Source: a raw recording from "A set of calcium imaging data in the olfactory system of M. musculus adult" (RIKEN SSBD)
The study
The authors use in vivo two-photon GCaMP imaging of sensory neuron cell bodies, their axon terminals in glomeruli, and mitral/tufted cells, comparing activity during nasal airflow and during odors at several dilutions.

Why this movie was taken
It is one trial of a series; a companion trial uses amyl acetate 1:2000. The stimulus here is an increase in nasal airflow (rates unknown), with artificial sniffing at one cycle per 0.6 s (inferred). The GCaMP signal is thought to come from mitral/tufted cell dendrites in glomeruli (inferred; GCaMP variant not recorded). Both panels show the same 437 x 24 µm strip, 0.66 µm per pixel. Top: gray fluorescence. Bottom: dF/F against the mean of 36-41 s; black no change, red +30%, yellow +80%, white +150% or more, blue -25%, cyan -50%. There are 263 frames, 0.106 s apart, each the mean of 3 scans, from 36.0 to 63.8 s of a 70 s recording. Stimulus times are not recorded; onset near 43 s is inferred from other trials, offset unknown. There is no breathing trace and no motion or bleaching correction, so drift or focus shifts can mimic dF/F changes. The trial was not chosen for its content and may be uneventful.

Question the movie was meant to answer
Does calcium in the glomerular layer change when nasal airflow is increased, and if so where, when and in which direction?

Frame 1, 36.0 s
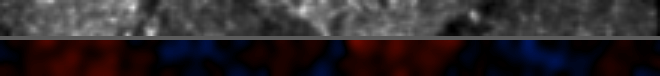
The strip crosses the glomerular layer of the olfactory bulb, where axons of sensory neurons sharing one odorant receptor converge on the dendritic tufts of mitral and tufted cells. Sensory terminals release glutamate, the tufts depolarize and calcium enters them, while periglomerular and short-axon interneurons limit both transmitter release and tuft excitation. GCaMP, probably in the tufts, reports that calcium. Other work shows that many olfactory sensory neurons also respond to mechanical force, so airflow alone can drive glomeruli. Raising the flow asks which glomeruli gain excitation and which are suppressed by inhibition.

At 36.0 s, before the inferred stimulus, the tufts are at rest but probably not silent. Textured neuropil fills several territories tens of micrometres wide, about the size of mouse glomeruli, separated by darker gaps that may be vessels or unlabelled cells. Two territories, one near an end of the strip and one just past its middle, sit slightly above their 36–41 s mean, by about 4% on average, while patches between and beyond them sit a few percent below. These patches roughly follow the tissue territories, as expected if glomeruli fluctuate separately with artificial sniffs or ongoing activity, but noise or a small focus shift could look similar in one frame.

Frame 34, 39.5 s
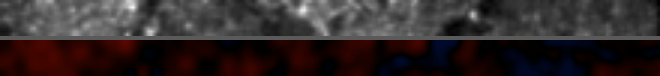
The tufts are at rest but already follow a rhythm of about one calcium pulse per 0.6 s, the inferred artificial sniff cycle. In the end territory and in the tissue beyond the bright oblique process, calcium rises near 36.6, 37.2, 37.8, 38.3, 39.0 and 39.5 s and sinks between, staying within about 11% of its mean. The two territories peak together, so one periodic input probably reaches both: each sniff may stir mechanosensitive axons enough to release a little glutamate. In other work most tufted cells, but few mitral cells, lock their calcium to sniffs without odor (PMC7378796), so tufted dendrites may contribute most.

The territory between the first dark gap and the process barely follows, and the one beyond the large dark gap swings by only about 1%, roughly half a cycle out of step. Tissue also shifts sideways by about 0.1 µm with the rhythm, too little to change whole territories this much, though movement in depth is untested. No glomerulus starts a sustained response. These pulses set the size a real airflow response must exceed.

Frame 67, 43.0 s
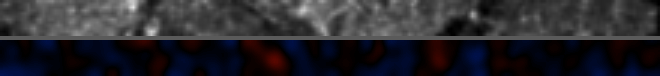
The glomerular tufts still show no sustained airflow response by 43.0 s, and the sniff-paced rhythm continues. Calcium in the end territory and beyond the oblique process peaks together near 40.2, 40.8, 41.4, 42.0 and 42.6 s, mostly within 5% above or 9% below the mean, so weak periodic drive to these glomeruli probably persists.

Two small rises fall out of step with it. At 41.8 s the territory between the first dark gap and the process stands about 3% up while its neighbours are 2-4% down. At 42.3-42.4 s the territory beyond the large dark gap is about 6% up while the rhythmic territories are near a trough; by 43.0 s both rises have gone. A shift of the whole field would not easily pick out one territory, so these may be local synchronous activity. In other work, gap junctions and glutamate spillover synchronize tufts sharing a glomerulus. Noise remains possible at this size.

The two small raised spots at 43.0 s lie near dark gaps, where slight movement could create them. The remaining tissue sits only 1-3% below baseline, too little to read as airflow-driven inhibition.

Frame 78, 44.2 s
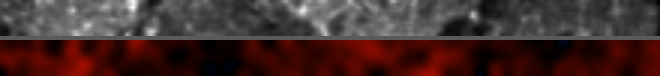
The tufts across most of the strip gain calcium together by 44.2 s, the first rise this broad in these notes and possibly the start of an airflow response. Increased flow could excite many mechanosensitive sensory axons at once, so glutamate would reach several glomeruli within one sniff. Within about 0.2 s calcium reaches 9-10% above baseline in the end territory and beyond the oblique process, about 5% beyond the large dark gap, and about 3% between the first dark gap and the process, so drive may differ between glomeruli.

Just before, the end territory misses a beat of its resting rhythm. After the pulse near 43.2 s it sinks to about 8% below baseline at 44.0 s with no pulse near 43.8 s, and the pulse beyond the oblique process is much reduced too. The dip ends sharply at the first dark gap and spares the neighbour, which carries little of the rhythm. Lost sniff drive, perhaps from a brief interruption while the flow is switched, or local inhibition could explain it.

The rise is no larger than the biggest resting pulse, and its near-simultaneity also fits a small focus shift. Persistence or growth would support airflow drive.

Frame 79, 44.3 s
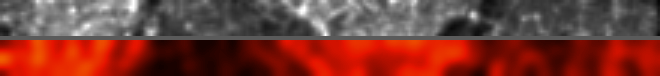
The tufts in two glomerular territories now take up calcium strongly. Within about 0.1 s, the end territory climbs from about 9% to 32% above baseline, and the one beyond the oblique process from about 10% to 29%. Their sensory axons probably fire together as the stronger airflow bends or stresses their cilia, releasing enough glutamate to depolarize many tufts at once. Recurrent excitation within each glomerulus may steepen the rise.

The territory beyond the large dark gap climbs in step but reaches only about 15%, and the one between the first dark gap and the process gains just 8%, mostly at its border with the process. The sharp limits at the gap and along the process suggest that glomeruli differ in mechanosensory input or in local inhibition, which calcium alone cannot separate.

The rise now exceeds the resting pulses about threefold, and the neuropil texture brightens in place. Both make the focus shift considered at 44.2 s less likely, so that weak broad rise was probably the response's beginning.

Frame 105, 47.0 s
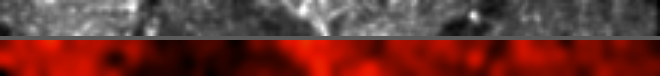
The airflow response peaks within about 0.7 s and then declines as a train of pulses, one per inferred sniff. In the end territory and beyond the oblique process, calcium reaches 54-63% above baseline at 44.5 s and 59-63% at 45.0 s, then peaks near 45.6 s (about 45%), 46.3 s (35-39%) and 46.8 s (about 30%), sinking between peaks. Each sniff probably renews glutamate release, while adaptation, GABA-mediated presynaptic inhibition and periglomerular inhibition could shrink successive pulses. At 47.0 s both are falling from the 46.8 s peak.

The territory beyond the large dark gap rises in step with the others, to about 35%, and decays in similar proportion, keeping about 45% of its peak around 46.8 s. Its input therefore looks weaker rather than later or briefer, and its pulses are faint. The territory between the first dark gap and the process gains at most about 16%, half a second later, perhaps from scattered light or glutamate spillover. The companion odor trial excites most of this territory strongly, so its tufts can respond; airflow simply drives them little.

The neuropil pattern stays in place, arguing against a focus shift.

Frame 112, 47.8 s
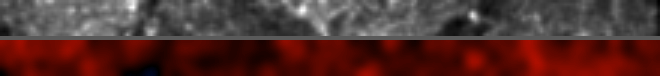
The two strongly responding glomeruli take up calcium again, extending the sniff-paced train that began with the response. After a trough at 47.1 s of about 19% in the end territory and 15% beyond the oblique process, the tufts reach about 28% and 25% near 47.3-47.4 s, roughly 0.6 s after the previous pulse. That is somewhat under half the peak size, as expected if adaptation or presynaptic inhibition weakens each sniff's glutamate release. Continuing pulses make an early airflow offset unlikely. The territory between the first dark gap and the process stays near 5-9%, preserving the selectivity.

Both strong territories then fall to about 9-12% by 47.8 s, over some 0.4 s. Meanwhile the territory beyond the large gap drifts up from about 11% to 16% at 47.7 s, out of step with them. Input arriving later in the sniff or lateral inhibition could produce this opposition, but sniff-linked tissue tilt remains possible because the change is only a few percent.

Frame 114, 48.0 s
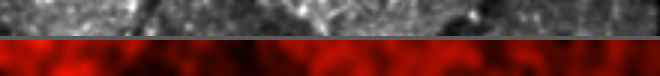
The two strongly responding glomeruli take up calcium yet again, so their tufts probably still receive pulsed excitation. From about 12% above baseline at 47.8 s, the end territory climbs steadily to about 19% by 48.0 s, and the tissue between the oblique process and the large dark gap goes from about 9% to 19%. The territory between the first dark gap and the process stays near 8%, so the selectivity persists, though the gap between strong and weak territories has narrowed as the response fades.

This rise is due about one inferred sniff after the 47.3-47.4 s peak and has the same rhythm as the earlier pulses. Each sniff probably triggers a fresh volley of glutamate from mechanosensitive axons, although without a breathing trace the link to inhalation is inferred from the period alone.

Beyond the large gap, the tufts ease slightly, from about 14% to 12%, again moving against the others. Drive at a different sniff phase or lateral inhibition could do this, but so could a respiratory tilt.

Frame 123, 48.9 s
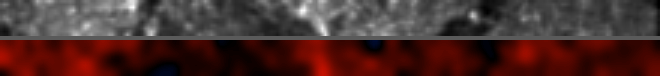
The two strongly responding glomeruli continue their rhythmic calcium pulses, which strengthens the case for sniff-paced drive. The end territory and the tissue between the oblique process and the large dark gap stand about 20-22% above baseline at 48.1 s, sink to about 12% by 48.3 s, climb to 22-23% by 48.6 s, then fall to about 9-12% by 48.9 s. The peaks are 0.5-0.6 s apart and nearly equal, so drive per sniff is holding rather than collapsing. Each inhalation probably triggers mechanosensitive axons to release glutamate onto the tufts.

Each fall takes about 0.2-0.3 s. Tissue shifts sideways by about 0.1 µm at the same rhythm, too little to produce pulses across whole territories, though movement in depth could add to them.

The weakly responding territory before the process behaves differently: it rises to about 12-13% at 48.2-48.3 s, when the others are at a trough, stays near 11% through 48.6 s and falls to about 4% by 48.9 s. This slower rise does not follow the sniff rhythm and may be local activity. The tufts along the process remain about 13% up at 48.9 s.

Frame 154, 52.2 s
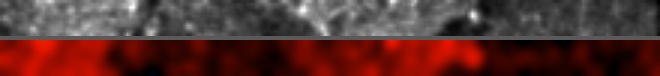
The two strongly responding glomeruli keep pulsing at the sniff interval, so weak airflow drive persists with no separate fall and recovery. Their calcium peaks near 49.1, 49.8, 50.4, 51.1, 51.6 and 52.2 s at about 12-20% above baseline, and sinks to about 3-9% between. Peak size varies from pulse to pulse but shows no steady decline, so adaptation and inhibition have probably settled to a level that still lets each sniff release some glutamate. The territory before the process stays near 1-9%, preserving the selectivity.

The territory beyond the large gap keeps a steadier level of about 5-13% and moves weakly against the others: it is about 13% when they are low at 49.5 s and about 5% when they peak at 52.2 s. Its swings have the sniff period but run roughly half a cycle out of step, as they did before the response. Its axons may be driven at another sniff phase, or its tufts may be released from lateral inhibition as the neighbours fall. Sniff-linked tilt could also do this, as the swings are only about 1% on average.

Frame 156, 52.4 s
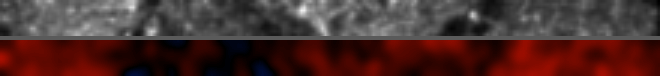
The strongly responding glomeruli are losing calcium while tufts beyond the large dark gap gain it, so the opposition between them recurs within half a sniff cycle. From 52.2 to 52.4 s the end territory falls from about 20% to 11% above baseline, and the tissue beyond the oblique process from about 17% to 8%. Beyond the large gap, calcium climbs from about 5% to 14%, reaching most of that territory. This is the downstroke of one sniff-paced pulse on one side and the upstroke of a weaker one on the other.

The sensory axons beyond the gap may be driven at another phase of each sniff; in other work, mitral and tufted cells prefer different sniff phases (PMC7378796), so a different mix of tufts could also contribute. Release from lateral inhibition is another possibility.

Tilt deserves weight too. The weakly responding territory sinks from about 7% to 2%, so nearly everything on one side of the gap falls as the other side rises. The bright spot beside the gap also dims, from about 26% to 9%.

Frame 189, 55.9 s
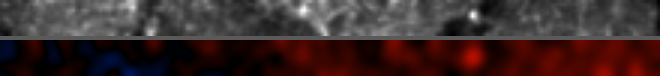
The strongly responding glomeruli lose most of their remaining excitation, so the airflow response is now close to rest. They still pulse at the sniff interval, near 52.8, 53.4, 54.0, 54.7, 55.2 and 55.8 s, but in the end territory the peaks shrink from about 15% above baseline to about 9% by 54.7-55.2 s and 4% at the last, and calcium is near zero by 55.9 s. Beyond the oblique process peaks still reach about 12% at 55.2 and 55.8 s, and about 7% remains. Adaptation, presynaptic inhibition or airflow offset could each lower the drive. Small patches below baseline in the end territory are too slight to establish inhibition.

The territory beyond the large gap falls to about 2% with the others near 54.3 s, so its opposition to them is not constant, then returns to about 10% at 55.0 and 55.9 s.

The compact bright spot beside that gap pulses in time with the tissue beyond the process, reaching 15-21% at each peak without fading as that tissue does. It may be a thick dendrite or juxtaglomerular cell sharing the same input, but slow focus drift at a dark edge could hold it up.

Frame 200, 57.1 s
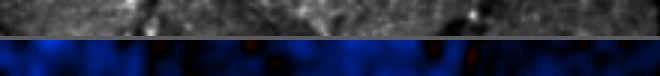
The tufts most excited by airflow now fall below their resting calcium, so the response probably ends in an undershoot. The end territory passes baseline near 56 s, is about 4% low at 56.6 s and about 9% low by 57.1 s, with a sharp edge at the first dark gap. Beyond the oblique process calcium follows within about half a second and reaches similar depth. The weakly responding territory between them stays within a few percent of zero, and the one beyond the large gap falls last, from about 10% above at 56.0 s to about 4% below.

The fall begins about 12 s after the response began, as long as the odor response lasts in the companion trial, so it probably marks the airflow offset. Resting tufts carry some sniff-paced calcium, so a return to the lower flow onto adapted sensory axons, lingering presynaptic inhibition or periglomerular inhibition could reduce it.

A decline over about 1 s is too fast for bleaching alone, and its glomerular pattern favours physiology. However, the process also dims slightly, so a focus shift may contribute; recovery toward baseline would help distinguish them.

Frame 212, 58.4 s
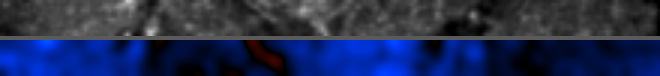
The undershoot deepens and persists, so the glomeruli most excited by airflow now carry the least calcium. From 57.1 to 58.4 s the end territory goes from about 9% to 16% below baseline, and the tissue between the oblique process and the large gap from about 9% to 17%. Sniff-paced pulses survive near 57.5 and 58.2 s but span only about 3-4%, less than half their resting size. Sniffs therefore probably still reach these glomeruli but release less glutamate each time, from adapted axons or lingering GABAergic inhibition; calcium alone cannot separate them. The weakly responding territory stays within about 3% of zero, apart from small raised patches at 57.7 s, and tufts beyond the large gap sit about 5% low.

Because the loss mirrors the earlier response map and the pulses shrink much more than the signal dims, reduced resting drive fits better than bleaching.

Some drift or focus change probably coexists: the bright spot beside the large gap fades to about 16% below baseline, while a narrow oblique band near the process brightens. Both follow fine structures, so local calcium changes are less certain there.

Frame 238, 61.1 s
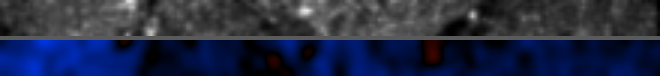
The strongly excited glomeruli stay below resting calcium, so the undershoot has now lasted about 4 s. The end territory remains roughly 11-16% low through 61.1 s, still sharply limited at the first dark gap. Such a duration outlasts fast GABA-A inhibition and fits slower GABA-B presynaptic inhibition or sensory axons recovering slowly from adaptation, though neither is tested here. Tufts beyond the large gap mostly sit about 5-9% low. In the companion trial, where odor did not excite them, they do not dim over the same period, so bleaching is a poor explanation and their loss probably also follows the airflow drive.

Between the oblique process and the large gap, calcium still pulses weakly at the sniff interval, easing to about 10% low near 59.3 s, sinking to about 16% at 59.6 and 60.8 s, then rising to about 6% low at 61.1 s. The last rise is larger than one weak pulse and could begin recovery, but raised spots appear beside the gap in the same frames, so movement is equally plausible, especially as the end territory does not follow.

The weakly responding territory is about 2% up at 58.8 s and 4% down at 59.3 s, within baseline swings.

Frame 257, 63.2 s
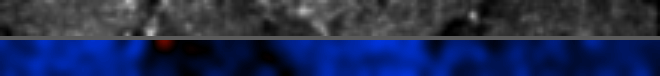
The glomeruli most excited by airflow remain below resting calcium, extending the undershoot to about 6 s with no lasting recovery. The end territory stays roughly 11-15% low, easing to about 8% near 62.3 s before deepening again. Between the oblique process and the large gap, calcium touches 4% below baseline at 61.2 s and falls to about 15% below by 63.2 s, so the possible recovery noted at 61.1 s was only a brief fluctuation. Weak pulses ride on it near 61.8, 62.3 and 62.9 s, so sniffs probably still drive these tufts a little. Raised spots beside the process and gap come and go until about 62.5 s, in keeping with slight movement.

The weakly responding territory stays within about 6% below zero, so uniform bleaching cannot explain the pattern. Slowly recovering sensory axons or lingering GABA-B presynaptic inhibition probably keep glutamate release low in the previously driven glomeruli. Local focus drift remains possible. Beyond the large gap, tufts sit about 5-8% low, probably for the same reasons, since they dim after airflow but not after the odor that left them unexcited.

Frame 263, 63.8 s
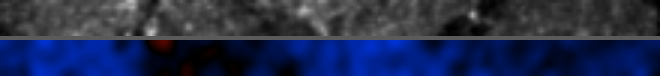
The glomeruli most excited by airflow end the movie still below resting calcium, so the undershoot lasts close to 7 s without lasting recovery. Between the oblique process and the large gap, tuft calcium eases from about 15% to 9% below baseline around 63.5 s, then sinks to about 14% by 63.8 s; the end territory eases less, from about 14% to 11% and back to 13%. This swing comes one sniff after the previous one and belongs to the weak rhythm that has run through the undershoot, so some sniff-driven input probably remains.

The weakly responding territory dips slightly as they ease and returns to about 2% below by 63.8 s, so slight tilt may add to the swing. The small raised spot at its border with the first dark gap persists, probably from drift.

Overall, airflow excited some glomeruli strongly and a neighbour little, and the same glomeruli later fell below rest with smaller sniff pulses. Reduced glutamate release from adapted or presynaptically inhibited axons probably explains this, although local focus drift and some bleaching may deepen the loss.

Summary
In each glomerulus, sensory axons sharing one odorant receptor release glutamate onto mitral and tufted cell tufts, while local GABAergic interneurons limit both release and excitation. From 36 to 43 s the tufts, the probable GCaMP source, showed small calcium pulses every 0.6 s, the inferred sniff cycle, in the end territory and beyond the oblique process. At 44.2 s calcium rose together across the responding territories. At 44.5-45.0 s it reached about 54-63% above baseline in the end territory and beyond the process, and about 35% beyond the large dark gap, while the territory between the first dark gap and the process gained at most 16%. Airflow probably drove mechanosensitive axons unequally. The response then declined as a continuous train of sniff-paced pulses, probably through adaptation or presynaptic inhibition, and ended near 56 s, about 12 s after it began. The most excited territories then fell about 10-17% below baseline and mostly stayed there to 63.8 s, with pulses about half their resting size, probably because their axons released less glutamate than at rest.

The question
The movie answers partly. Calcium in the glomerular layer does change, first upward: strongly in the end territory and beyond the oblique process, more weakly but at the same time beyond the large gap, and little in the territory before the process. Frames at 44.3-45.7 s show this most clearly, because the rise far exceeds the 36-43 s pulses and the neuropil brightens in place. Frames at 57.1-63.8 s show a later decrease in much the same places, less securely, since drift and bleaching are uncorrected. The response starts about 1 s later than the onset inferred near 43 s, and the companion odor response starts at 43.3 s, so the true flow onset is uncertain. Without recorded stimulus times, a breathing trace or repeats, one trial cannot prove that airflow caused either change.

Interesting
1. The glomeruli most excited later fall below rest for about 7 s, and their sniff pulses shrink to about half. Adapted axons or GABA-B presynaptic inhibition may reduce resting sniff-driven release. The territory beyond the large gap dims after airflow but not after the odor that left it unexcited, which argues against bleaching. Confidence is moderate. Repeats with recorded airflow offset and a second, calcium-insensitive fluorophore would test for focus drift; a GABA-B antagonist and axon-terminal imaging would separate the mechanisms.

2. Calcium pulses every 0.6 s before, during and after the response, suggesting that each sniff renews glutamate release. Their amplitude beyond the process goes from about 5% at rest to 8% early in the response and 2-3% afterwards, while sniff-linked sideways tissue movement stays near 0.1 µm, so movement alone is unlikely. Confidence is moderate, because movement in depth was not measured. A sniff trace, varied sniff rates and motion correction would test this.

3. The territory beyond the large gap rises with the others at 44.2 s, yet its weak sniff pulses, about 1%, mostly run half a cycle out of step with theirs, before, during and after the response. Input at another sniff phase or lateral inhibition could do this. Confidence is low because tilt could produce it. Sniff-aligned averaging with volumetric imaging, then local GABA receptor block, would test it.

